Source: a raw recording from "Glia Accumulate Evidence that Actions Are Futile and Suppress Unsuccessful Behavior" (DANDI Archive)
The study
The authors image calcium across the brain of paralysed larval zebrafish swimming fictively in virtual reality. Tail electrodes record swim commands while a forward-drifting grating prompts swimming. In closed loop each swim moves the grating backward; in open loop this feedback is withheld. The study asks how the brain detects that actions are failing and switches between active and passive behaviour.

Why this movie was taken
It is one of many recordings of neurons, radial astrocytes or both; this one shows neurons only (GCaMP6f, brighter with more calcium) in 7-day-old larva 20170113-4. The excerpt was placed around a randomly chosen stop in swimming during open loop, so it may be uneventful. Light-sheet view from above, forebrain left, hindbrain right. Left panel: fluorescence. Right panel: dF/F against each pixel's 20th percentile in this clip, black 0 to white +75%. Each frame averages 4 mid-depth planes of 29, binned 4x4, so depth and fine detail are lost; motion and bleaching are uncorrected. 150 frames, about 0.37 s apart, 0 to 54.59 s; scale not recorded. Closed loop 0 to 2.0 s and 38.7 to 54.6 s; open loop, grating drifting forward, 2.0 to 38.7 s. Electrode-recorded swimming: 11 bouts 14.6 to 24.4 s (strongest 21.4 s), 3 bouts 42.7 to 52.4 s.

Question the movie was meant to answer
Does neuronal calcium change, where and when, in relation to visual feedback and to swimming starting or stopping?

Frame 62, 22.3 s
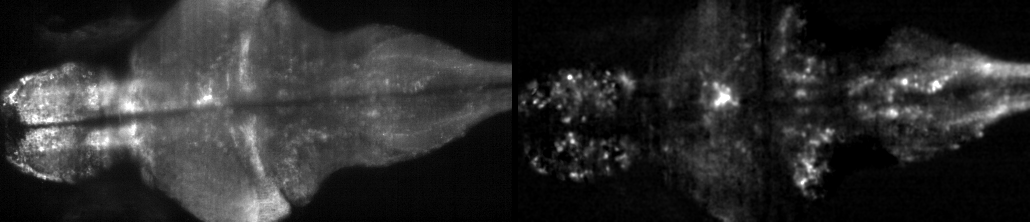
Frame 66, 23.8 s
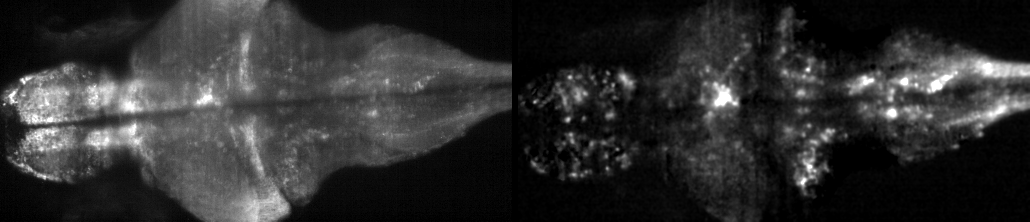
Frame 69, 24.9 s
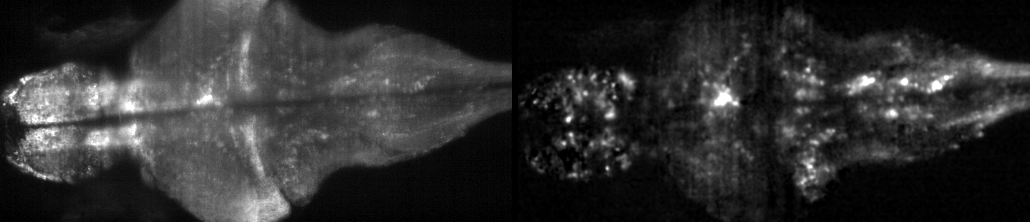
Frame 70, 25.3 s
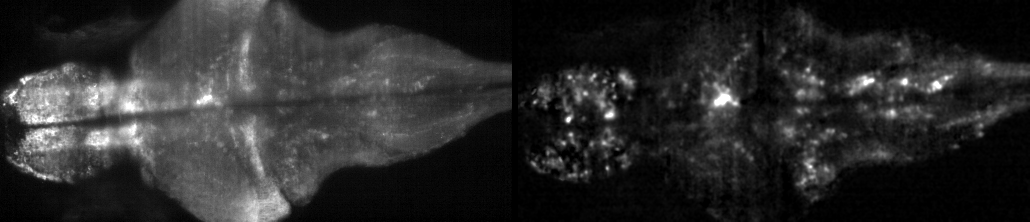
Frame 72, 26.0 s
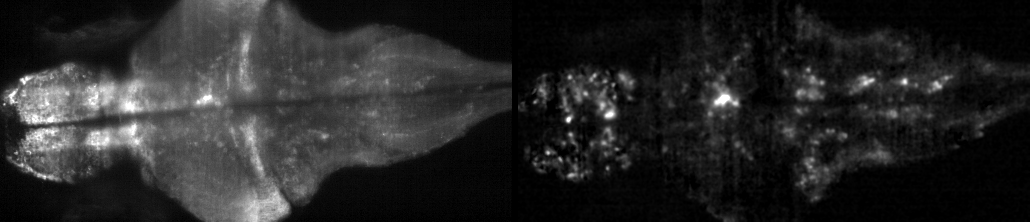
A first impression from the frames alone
Lateral hindbrain begins to recover before the swim output collapses. Seen (earlier notes): both patches return from below baseline to near zero at 24.2 s while the caudal bands are still high. The last bout is at 24.4 s; the bands drop and the patches jump to 12 to 17% at 24.9 s. Inference: recovery starting before the last command would favour a cause of stopping over simple release at its end. The lead is only one or two frames, and a pause between bouts could do the same.

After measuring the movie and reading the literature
Side hindbrain patches brighten when swimming pauses
Two patches at the sides of the fish's hindbrain dim during swim commands and brighten when commands pause; the small brightening just before the last swim is probably one of these ordinary pauses, though too few stops were available to exclude a slightly larger recovery before giving up.

First, what is missing. The claim needs electrode-recorded times of each bout, faster imaging and a perturbation. None was available; the tests below use bouts inferred from calcium.

Two crescents at the lateral edges of the hindbrain dim while this fish swims in vain and brighten after it stops. The reader proposed that they recover before the last swim command, favouring a cause of stopping.

The small step is there. At 24.18 s both patches rise from about -8/-10% to -3/-4% while the caudal bands remain at 58%. They are still below baseline, at a level already seen at 21.3-21.6 s. The large rise, to +11/+13%, comes at 24.91 s together with the caudal collapse; patch half-rise (24.73 s) and early band fall (24.66-24.75 s) coincide.

The patches fluctuate throughout, together on both sides and opposite to the caudal motor bands, with no resolvable lag. In-plane movement is negligible; depth motion was not measured. Earlier in this run, rises at 16.1, 18.0 and 18.7 s accompany caudal falls and the fish swims on. Yet the step does stand out from the quiet frames just before it, and exceeds what the small caudal fall predicts: 5.3% against 1.5%, residual SD 2.9%.

The opposition survives split-half testing in 4 of 5 other movies, weakly in the fifth. Rises are common in earlier pauses: 27 of 91 earlier caudal-falling frames against 8 of 17 in the last window (p=0.17), and 24 of 72 non-final against 6 of 10 final inferred bouts (p=0.16). One test goes the other way: the last window contains a rise in 8 of 10 runs where 4.0 are expected (p=0.0008). It weakens to 5 of 10 (p=0.12) at a 5% threshold and to 6 of 8 (p=0.10) without one movie with a poor mask. A modest enhancement is therefore not excluded. A cause of stopping is untested.

One-frame timing could also come from sampling: planes within each 0.37 s volume are taken at different moments and then averaged.

The likeliest identity, inferred, is the lateral medulla oblongata, L-MO. The nearest paper opened, PMC12889612, describes L-MO as anticorrelated with vigour and oscillating in phase with swim initiation; PMC12265949 shows persistent activity after futile struggle. Lateral-line neuropil silenced by efferent copy is an alternative (PMC6947483). The source Cell paper could not be opened.

Conclusion: most likely an ordinary between-bout release of a known swim-anticorrelated region. The early-trigger reading is not supported by this clip, and the wider sample leaves it open only as a small effect.

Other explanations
(1) Extra recovery before the final bout, possibly contributing to the stop: about 15%. For: the enrichment at 4% and the consistent lean; the quiet run before frame 67; L-MO is reported to suppress swimming. Against: not significant when conditioned on caudal falls or bouts, not robust to threshold or to leaving out one movie; no overall lag lead, although -1 and +1 frame correlations are of the opposite, positive sign expected of alternation; patch half-rise minus caudal 20% fall is -0.46 to +1.16 s over 10 stops, 3 of 10 negative, and these automatic crossings are sometimes at an earlier pause. Cause is untested in any case. (2) A sampling fluctuation about 10%: photon noise is unlikely since left and right wobble together, r 0.92-0.96, but one 0.37 s volume cannot be ordered against one bout. (3) Identity: lateral-line/MON neuropil silenced by efferent copy rather than L-MO. For: transmission is suppressed in fictive swimming and recovers in about 100 ms (PMC6947483). Against: the rebound to roughly 15-19% decays over about 10 s, more like L-MO. Untested here; under it the rise follows a pause. (4) In-plane motion: not supported.

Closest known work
Nearest: PMC12889612 (opened; 2026 preprint). L-MO anticorrelated with swim vigour, dominant in its motor-negative map (Fig. 4F caption), spontaneously oscillatory with a consistent phase relation to swim initiation, proposed to cyclically suppress and release motor circuits (Fig. S6B-D, not viewed). Same: sign, position as described, bout-by-bout cycling, enhancement in the passive state. Differs: no last-bout lead in passages read. Left as new: only the unproven possibility of a larger rise before the final bout. PMC12265949 (opened; Science 2025): L-MO anticorrelated with swim vigour (Fig. 4B caption), persistently active after futile struggles, drawn as mutually inhibitory with motor regions; same suppression and later activity, but no last-bout timing in passages read. PMC6947483 (opened): efferent-copy suppression of lateral-line transmission in fictive swimming; same sign and fast recovery, different structure, no seconds-long rebound in passages read. PMC13104814 (opened): no L-MO passage found in its text, not close.

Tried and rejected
Could processing produce it? The change panel clips values below baseline, so all numbers come from the left panel, still 8-bit display data linearised by me. Averaging 4 planes and 4x4 binning mix cells and neuropil and cannot separate overlapping signals; planes are recorded at different moments within a 0.37 s volume, so a one-frame lead over a bout cannot be resolved. Baseline choice affects 'near zero'. The excerpt was placed around a stop, so stops are selected and few. These cannot easily make the bilateral wobble but can make the apparent one-frame lead. Circularity: in the other movies my masks were chosen by anticorrelation with the caudal bands, so correlations in checks are biased; split-half masks keep the effect in 4 of 5 others. In the main movie, held-out values are -0.61 and -0.57. Rejected: in-plane motion; photon noise for the wobble. Not established: patch lead in lags, enrichment before final bouts. The raw 27 to 8 count is not itself evidence, because the last window is much shorter than the rest of a run. A check failed on a syntax error; a check ended with a print error after its 4% line, so its 5% gap comparison was not obtained. The last detected caudal maximum is only approximately the last bout; several tests were tried without correction.

